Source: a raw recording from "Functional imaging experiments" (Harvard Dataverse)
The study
Two-photon imaging of one mushroom body output neuron type per fly (MBON03, MBON04 or MBON22) in 27 tethered flies. Each fly has five 5-minute trials: alone, before, during, and 1 h and 2 h after a second fly enters the arena. Housing labels are inferred to mean single- or group-housed.

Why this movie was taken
It is the first trial, the fly's own control: alone, 10 min after mounting. The adult female Drosophila (labelled "iso", inferred single-housed) is head-fixed on an air-supported ball. MBON03 (MBON-beta'2mp) neurites express GCaMP6s and tdTomato. Three panels show one field. Top, green: GCaMP6s (calcium). Middle: GCaMP6s dF/F, black (0 or less) through purple and orange to pale yellow (2 or more); F0 is each pixel's 20th percentile over the movie, with dim pixels damped. Bottom, magenta: tdTomato, a calcium-insensitive structural marker. Single plane, 0.311 µm/pixel, orientation unknown; 300 frames 1.00 s apart (0 to 300.6 s), each the mean of 8 raw frames. Aligned on tdTomato and smoothed, edges filled by reflection. Focal drift, deformation and bleaching are uncorrected, so changes shared with tdTomato may not be calcium. The authors excluded the first minute from analysis. No timed stimulus; walking is not shown.

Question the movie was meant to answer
How does the GCaMP6s signal in MBON03 neurites behave over five minutes in a fly that is alone, where and when does it change if at all, and does tdTomato change with it?

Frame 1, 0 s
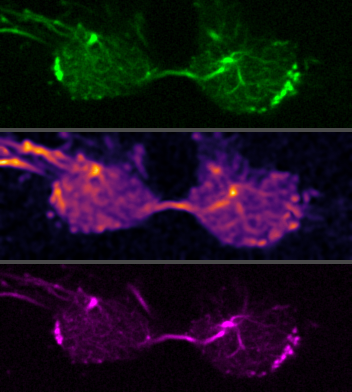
MBON03 is one of the neurons that reads out the mushroom body. From other work, its dendrites sample Kenyon cell axons in the β'2m and β'2p zones of the medial lobe, dopamine neurons adjust those synapses, and its glutamatergic axon carries the result to neighbouring protocerebral neuropil. There is one such cell per hemisphere, and each crosses the midline to arborise in the opposite lobe (PMC4273437). Calcium enters its neurites with synaptic input and depolarisation, and GCaMP6s reports this with a slow decay, so at one frame per second we see summed activity rather than single spikes. This trial asks how the neurons behave without a companion, before social experience is tested.

Two meshes of fine neurites, probably the arbors of the left and right MBON03 cells, are joined by a thick process that probably carries their crossing neurites. Thicker trunks, and bead-like swellings along the outer margins that may be boutons, shine in both GCaMP6s and tdTomato, so much of their brightness reflects how much neurite lies in the plane.

The neurites begin above their own low baseline: dF/F is moderate across both arbors and higher in the connecting process, the bundle entering one arbor and a few branch nodes. This is widespread rather than confined to one branch, and could be elevated calcium as laser scanning begins, or unbleached indicator or focus. One frame cannot separate these.

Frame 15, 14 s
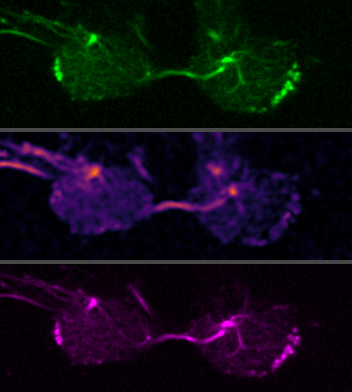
MBON03 begins the trial in a brief calcium-rich state that is probably a response to the start of laser scanning. GCaMP6s climbs across both arbors and the connecting process, peaking at 1 to 3 s, then falls by almost 40% in both meshes by 14 s. tdTomato shows much the same structures at 0, 2, 9 and 14 s and its mesh loses only 5 to 10% over the fall, so focus cannot explain it. Bleaching alone would not produce the initial rise, though it may add to the decline. This fly's other trials open in much the same way, with the signal highest in the first few seconds and then falling, which points to the onset of scanning, through visible light or heating, rather than to a chance burst. Because both arbors move together, input shared by the two neurons is more likely than a local event at one branch.

The flares in the connecting process and the main branch node at 5, 7 and 12 s are different. Each comes with a curved neurite appearing in tdTomato, so the brain has probably shifted through the focal plane. The trunks' remaining signal at 14 s may likewise partly reflect a baseline set when they were out of focus.

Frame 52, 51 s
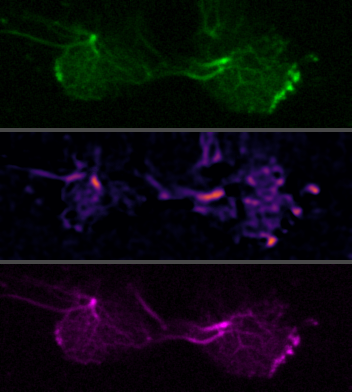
MBON03 dips and recovers here, then holds a fairly steady level while the brain moves through the focal plane. After a mild increase near 20 s, both meshes dim to a trough at about 27 to 29 s. At closely similar depth, GCaMP6s is lower at 27 s than at 15 s by about 17% on the left and 10% on the right, and between 28 and 32 s it regains about 20% on both sides while tdTomato in the mesh stays level. A dip and recovery within seconds, shared by both arbors, suits a brief drop in synaptic drive and cannot be bleaching. By 36 s the signal is a little higher again, and at 45 s it sits close to its 14 s level.

The patchy dF/F at 26 s has a second cause: the curved neurite returns in tdTomato, so the bright spots at the node and left boutons follow depth.

By 51 s another depth is in view: tdTomato shows a second process beside the connecting one, differently branched neurites in both arbors and new boutons beyond the margin. The bright dF/F spots follow these structures, so neither they nor the dark mesh shows that calcium changed. Muscle contractions during walking, feeding movements or abdominal pumping can displace a fly's brain, but the cause here is unknown.

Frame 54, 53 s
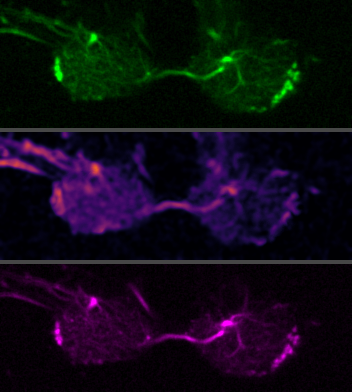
MBON03 shows little firm change here; most of the return of signal comes from the brain moving back through the focal plane. By 53 s dF/F again fills the left arbor's mesh smoothly and GCaMP6s brightens along the incoming neurites, but tdTomato shows the plane is once more close to that of 45 s. Against that moment, GCaMP6s in the left mesh is only about 5% higher and in the right mesh about 7% lower, with tdTomato changing by a similar few per cent. The dark mesh at 51 s was therefore largely a matter of depth, and a new calcium event is not established. A small left-sided gain remains possible, since that mesh already brightens between 51 and 52 s while the brain is still displaced, by more than tdTomato does.

The right arbor stays weaker. Because each MBON03 crosses the midline, the two arbors probably belong to different cells, so they could receive different input, but a tilted brain would produce the same difference. The connecting process, right branch node and left outer boutons change in tdTomato too, with the connecting process returning as a single bright strand and the second one beside it gone.

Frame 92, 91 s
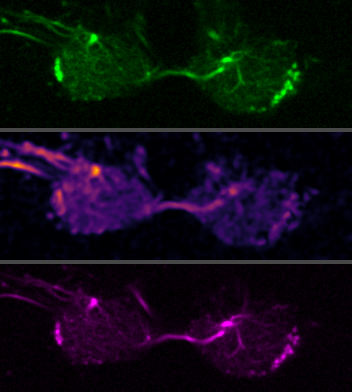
MBON03 fluctuates in calcium across both arbors through this interval, while the brain rocks between depths. Both meshes fill by about 56 to 58 s, thin to a low at 72 to 74 s, then brighten sharply: between 76 and 77 s, with tdTomato closely matched, GCaMP6s rises by more than 20% in both meshes at once. Signal stays high near 78 s, falls again by 88 s, and is raised once more at 91 s. Two further comparisons at matched depth support this: both meshes are about 20% brighter at 85 s than at 73 s, and dimmer at 88 s than at 83 s, by about 25% on the left and 13% on the right, while tdTomato changes by only a few per cent. Swings of this speed on both sides suit waxing and waning synaptic drive shared by the two neurons; bleaching cannot produce the rises.

At 72 and 85 s, and partly at 66 s, the curved neurite appears in tdTomato, the left boutons break up, and dF/F collapses into bright spots at the node, connecting process and boutons. That pattern repeats with depth, so those flares are not calcium events. The left arbor's greater dF/F at 53, 59, 78 and 91 s also returns with one depth, so it may partly be a property of the plane.

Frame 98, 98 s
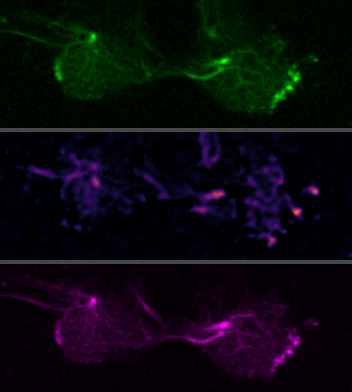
MBON03 loses calcium across both arbors over about five seconds, just before the brain slips to another depth. The mesh starts to dim after 93 s and steps down through 95, 96 and 97 s. At 97 s the structures in tdTomato closely match those at 92 s, yet GCaMP6s is about 18% lower in the left mesh and 14% lower in the right, and dF/F is weaker along the incoming neurites, connecting process and node. A decline this broad, spread over several frames and without matching tdTomato loss, suggests reduced input or depolarisation in both neurons. Meanwhile, from 92 to 96 s, the curved neurite strengthens in tdTomato and dF/F concentrates in the connecting process, right branch node and left boutons, repeating the depth-linked pattern.

At 98 s the second process beside the connecting one returns, much as at 51 s, so the remaining dF/F spots mark displaced structures. The brain passed through nearly the same depth at 90 s, and against that moment GCaMP6s is lower by about a quarter on the left and an eighth on the right while tdTomato changes little, so the fall continues despite the shift. The cause of the movement remains unseen.

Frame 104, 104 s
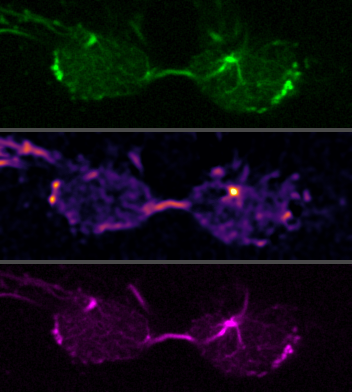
MBON03 starts a calcium rise in both arbors at 104 s. At 101, 102 and 104 s, tdTomato shows the same curved neurite, node and connecting process, and the same bright node and boutons stand out in dF/F, so depth is closely matched. At 101 and 102 s, dF/F in the mesh is faint and patchy; at 104 s it fills both meshes, after a slight start at 103 s. From 102 to 104 s GCaMP6s gains about 20% in the left mesh and 40% in the right, while tdTomato shows no gain. A rise in fine neurites on both sides within about two seconds suits Kenyon cell or other input shared by the two MBON03 cells, whose arbors probably lie on opposite sides.

The node, connecting process and outer boutons were already bright at 101 s, so most of their dF/F comes from depth. The low mesh signal at 99 and 100 s, with the connecting process single again, favours the earlier decline being real. What drives the new rise is unseen, and its duration is not yet known.

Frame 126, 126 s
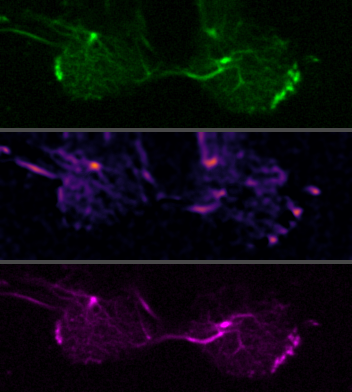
MBON03 probably goes through separate calcium fluctuations in both arbors, even with the fly alone and no timed stimulus. The rise at 104 s is short: tdTomato shows nearly the same neurites at 104, 108 and 115 s, while dF/F in both meshes weakens slightly, then falls to sparse traces. By 119 s it refills both meshes more strongly than at 104 s, without a comparable tdTomato gain, and remains raised at 122 s. Changes over a few seconds on both sides fit shifting shared input, such as Kenyon cell drive or brain state, but the source is unseen.

Neurites or tissue above the right arbor also brighten in GCaMP6s at 119 s. They have almost no tdTomato there, so focus cannot be checked and they may not belong to MBON03.

The mesh is weak again at 126 s. tdTomato shows a depth closer to 111 s, when both meshes were fuller, so calcium has probably fallen, though the match is imperfect. The node's persistent flare at 104, 108 and 115 s confirms it follows depth.

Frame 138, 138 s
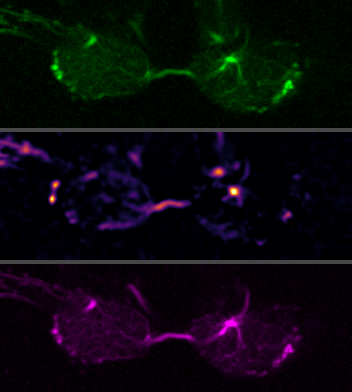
MBON03 probably has another raised-calcium period in both arbors, then loses it as the brain slides to another depth. Between 126 and 128 s, dF/F spreads from sparse traces into both meshes, but tdTomato in the connecting process becomes more continuous, so the start coincides with a small focus change. From 128 to 132 s the neurites in tdTomato are closely matched, while dF/F strengthens modestly at 130 s and holds, more strongly on the left. A few seconds of sustained signal in fine neurites suits ongoing synaptic input rather than a single brief burst.

At 136 and 138 s the curved neurite is back in tdTomato, and the node, connecting process and left boutons flare with it, so those flares again follow depth. The mesh empties as this happens. Because it was full at 104 and 119 s with the curved neurite in view, depth alone may not explain the emptying; calcium probably falls too, although the exact planes may differ.

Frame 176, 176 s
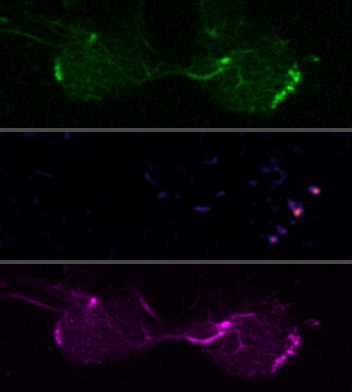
MBON03 settles into a low-calcium state here, with no new rise across the arbors at any moment between 138 and 176 s. From 144 to 157 s and again at 170 s, tdTomato shows closely similar branches, yet the faint dF/F in both meshes at 144 s thins and is almost gone by 170 s, and the connecting process and incoming neurites also weaken. Over those 26 s GCaMP6s in the meshes falls by just over a fifth while tdTomato falls by 6% or less. A second depth, at 163 and 176 s, repeats this more weakly across the right arbor.

A decline over tens of seconds at two depths suits falling synaptic drive or less depolarisation, but GCaMP6s may bleach faster than tdTomato, so gradual dimming is weaker evidence than the earlier quick rises and falls.

The brain also lurches out of focus at 153 s: tdTomato in the left mesh drops by more than half with GCaMP6s, and both return within a second. No calcium rise follows, so a large displacement does not by itself raise MBON03's calcium, or the appearance of it. A smaller shift at 175 s is likewise followed by a quiet mesh.

The right outer boutons stand out in dF/F only at 163 and 176 s among the moments compared, when tdTomato shows a bouton beyond the margin and a changed node, so they mark depth rather than local calcium entry.

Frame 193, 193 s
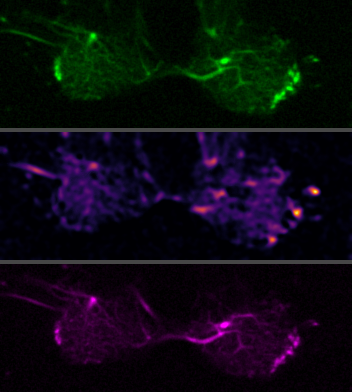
MBON03 leaves its low-calcium state with a rise across both arbors, among the best-supported events of the trial. At 176 and 193 s tdTomato shows closely matched branches, node and boutons, with no overall gain, yet GCaMP6s climbs by about two thirds in both meshes and dF/F goes from nearly empty to filling them, along with the incoming neurites and parts of the connecting process. Such breadth on both sides suits synaptic drive shared by the two neurons.

Calcium stays low at another depth from 179 to 185 s. At 186 and 187 s both markers dim and blur, so the brain has moved out of focus. By 188 s tdTomato is sharp again and the mesh is still nearly empty; at 189 s GCaMP6s gains about a quarter on both sides at the same depth, and it keeps building to 193 s. The rise therefore begins just after the displacement, in view, and builds over seconds. A movement or change in arousal could link the two, but this is a guess, since the similar lurch at 153 s brought no rise.

This recovery shows bleaching alone cannot explain the earlier low state. The right boutons were already bright at 176 s, so only their modest further gain may be calcium. Neurites above the right arbor brighten too, as at 119 s, but their identity remains uncertain.

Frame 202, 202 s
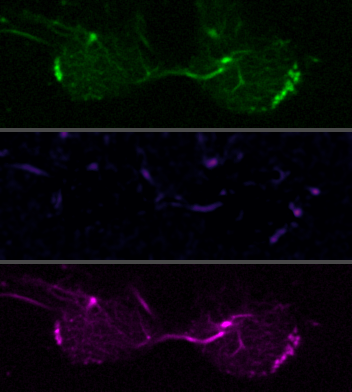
MBON03 ends its raised-calcium period, with both arbors emptying over about eight seconds. The signal peaks at 193 to 194 s. The brain still rocks between two close depths, but the fall appears at each: at one, dF/F drops from filled meshes at 193 s to scattered traces at 199 s and fewer at 201 s; at the other, with the connecting process continuous, it steps down through 195, 196, 197 and 202 s. tdTomato keeps the fine mesh and trunks throughout, and bleaching is too slow to explain this, so falling calcium is well supported and the 193 s rise looks like a real, transient event.

The decline spans several frames, longer than the sensor's decay alone would probably require, so synaptic drive or depolarisation probably tapered rather than stopping abruptly. Both sides fall together, again suggesting shared input.

The right outer boutons stay bright at 199 and 201 s while the mesh empties, so their brightness at 193 s was largely depth-linked. The neurites above that arbor are less clear: they also reappear at 199 to 201 s, yet they were faint at 190 s and bright at 193 s with the same MBON03 structures in focus, so depth may not be their only cause.

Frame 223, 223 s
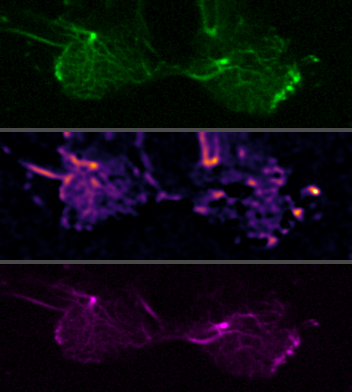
MBON03 stays in its low-calcium state for more than ten seconds, then enters another rise across both arbors, strongest on the left. From 205 to 213 s dF/F in the fine mesh is nearly absent. At 216 s both markers dim together, so the brain has left the focal plane, but at 217 s tdTomato is largely back and the mesh is still empty. The rise then starts in view at 218 s, shows in both meshes by 219 s, and by 223 s GCaMP6s has about doubled in the left mesh and gained three quarters in the right, while tdTomato changes by a tenth or less. The left node and incoming neurites brighten with it; the connecting process gains little. Input stronger to one of the two neurons, or a tilted brain, could explain the asymmetry.

This repeats the order at 186 to 193 s: displacement, then rising calcium within about two seconds of focus returning. Two such pairings make a link with movement or arousal plausible, but the lurch at 153 s was not followed by a rise, and walking is unseen.

The right boutons and the tube-like outline above that arbor already stand out at 205 and 213 s, so much of their signal follows depth; with almost no tdTomato, that outline may not be MBON03.

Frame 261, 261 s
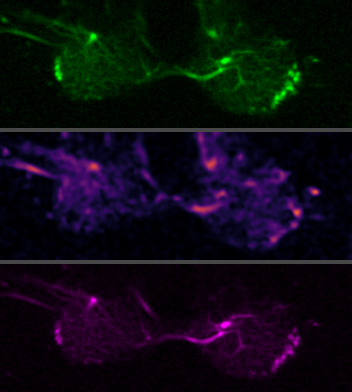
MBON03 does not settle after the 223 s rise: two further calcium peaks cross both arbors, at about 230 and 244 s, with clear falls between. The mesh thins at 227 to 228 s, then GCaMP6s jumps by about 20% on the left and 15% on the right between 229 and 230 s with tdTomato unchanged. By 241 s it has lost about 30% on both sides. From 241 to 244 s it climbs again, by nearly half on the left and over a third on the right, at closely matched depth, and eases by 248 to 250 s, faster on the left. From there to 261 s both meshes hold a moderate level with only small ripples. Rises within one to three seconds and falls over several suit bursts of synaptic drive reaching both neurons, and rule out bleaching as the main cause.

Measured against tdTomato, the 244 s rise is equally large in the two arbors, about 40%, even though dF/F looks stronger on the left. Much of the left bias, here and probably at 223 s, therefore reflects the plane and baseline, which weakens the case for input focused on that side.

The outline above the right arbor loses about half its dF/F between 236 and 255 s at similar depth, while GCaMP6s in the mesh is almost unchanged. That suggests a source partly independent of MBON03, though its identity remains uncertain.

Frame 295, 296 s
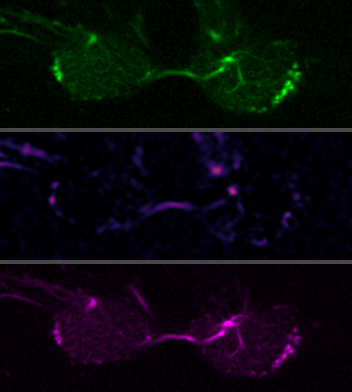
MBON03 keeps fluctuating in calcium across both arbors, then falls back to a low level as the trial ends. Both meshes brighten from 261 s to a peak at 263 to 264 s, lose about a fifth to a quarter of their GCaMP6s by 268 s, and regain it by 272 s, with tdTomato showing closely similar branches and changing by only a few per cent. The left mesh dips for a moment at 277 s, partly as focus shifts, and both are full again from 279 to 283 s. Bleaching cannot explain these recoveries, so synaptic drive probably waxes and wanes over seconds with the fly still alone.

The last raised period ends quickly: between 283 and 287 s both meshes lose over a fifth of their GCaMP6s, more than tdTomato does. A faint signal lingers to about 293 s, including at 290 s, where depth matches 273 s and GCaMP6s is still clearly lower. By 296 s the meshes are almost empty; tdTomato keeps the fine mesh, though its altered node shows that depth has shifted again.

The outline above the right arbor stays bright at 267 s while the mesh dims, which favours a partly separate source.

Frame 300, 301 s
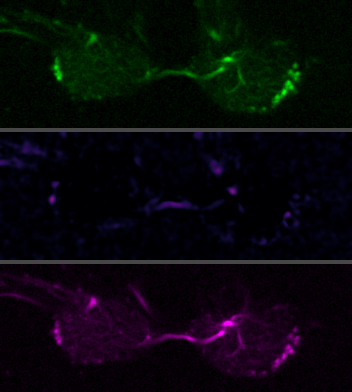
MBON03 ends the trial at a low calcium level, with no new rise across either arbor. The fine mesh stays nearly empty in dF/F from 296 to 301 s, although tdTomato shows its neurites throughout. At closely matched depth, GCaMP6s in both meshes is about 10% lower at 301 s than at 296 s without tdTomato loss, and the incoming neurites, connecting process and node weaken too, so calcium eases slightly further. Yet this is not the lowest point of the trial: at similar depth, GCaMP6s is still about 10 to 20% brighter than at 180 or 211 s even though tdTomato has dimmed since. The dF/F map shows everything below its baseline as black, which hides that difference.

Between 298 and 300 s the brain shifts depth: the connecting process fades in tdTomato and a bouton appears beyond the right margin. The bright right boutons in dF/F come and go with that shift, so they do not show local calcium entry. The outline above the right arbor also dims by 301 s, leaving its source unsettled.

Over five minutes alone, then, MBON03 alternates between low calcium and rises lasting seconds, shared by both arbors and not matched by tdTomato. Fluctuating synaptic drive or internal state could explain this, but the trigger remains unseen.

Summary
MBON03 collects Kenyon cell input, which dopamine neurons can adjust, and passes it to other brain areas. Calcium in its neurites follows synaptic drive and depolarisation, summed by GCaMP6s over seconds. In this fly, calcium peaked across both arbors at 1 to 3 s, then fell by 14 s, probably a response to the start of scanning because this fly's other trials open in much the same way. It then dipped at 27 to 29 s and rose by 32 s, near 57 s, at 77 s, by 91 s, and at 104, 119 and about 130 s, with falls between. The neurites sank to a low state by 170 s, refilled at 189 to 194 s and emptied by 202 s. From 218 s calcium rose again, with peaks near 223, 230, 244, 264, 272 and 280 s, before falling to a low, though not its lowest, level by 296 to 301 s.

Both arbors usually changed together, and because each MBON03 crosses to the opposite lobe (PMC4273437) they are probably two cells, so shared input is likely. The brain also moved repeatedly through the focal plane, making the branch node, connecting process and boutons flare without good evidence of calcium entry, as at 138 s.

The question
The movie answers this partly. MBON03's GCaMP6s signal fluctuates without a timed stimulus, mainly across the fine mesh of both arbors, in rises lasting seconds. The best evidence comes where tdTomato keeps the same structures: GCaMP6s rises by over 20% between 76 and 77 s, by about two thirds from 176 to 193 s, falls by over a third from 194 to 202 s, and rises by over a third from 241 to 244 s. tdTomato does change at other times, with depth, so local flares in trunks and boutons (51, 72, 138 s) are not reliable calcium events. Both markers also dim slowly: from 1 s to 301 s tdTomato in the mesh falls by over a third, so bleaching contributes to slow declines, but it cannot produce the repeated rises. Exact event sizes and triggers remain unresolved.

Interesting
First, the two arbors rise and fall together: GCaMP6s relative to tdTomato is strongly correlated between them (about 0.95 after the first minute) with no lag visible at one frame per second. I am confident of the synchrony, but not its cause; two cells on opposite sides could share Kenyon cell drive, dopamine or brain state. Faster volumetric imaging with one side's Kenyon cell input silenced could separate these.

Second, the brain lurches out of focus at 186 and 216 s, and calcium starts to rise within about two seconds of focus returning, with the onset in view. Movement or arousal might drive MBON03. Against this, the lurch at 153 s is followed by no rise, and this fly's next trial shows similar rises without such lurches. Synchronised ball tracking, leg video and volumetric imaging would test this, compared with flies expressing GFP instead of GCaMP6s.

Third, the tube-like outline above the right arbor has almost no tdTomato. It stays bright at 267 s while the mesh dims, and loses about half its dF/F from 236 to 255 s while the mesh hardly changes. It may be another cell, non-neuronal tissue or autofluorescence; I am moderately confident that its signal is partly separate, but cannot identify it. Imaging flies without GCaMP6s, followed by staining and high-resolution stacks, could identify it.

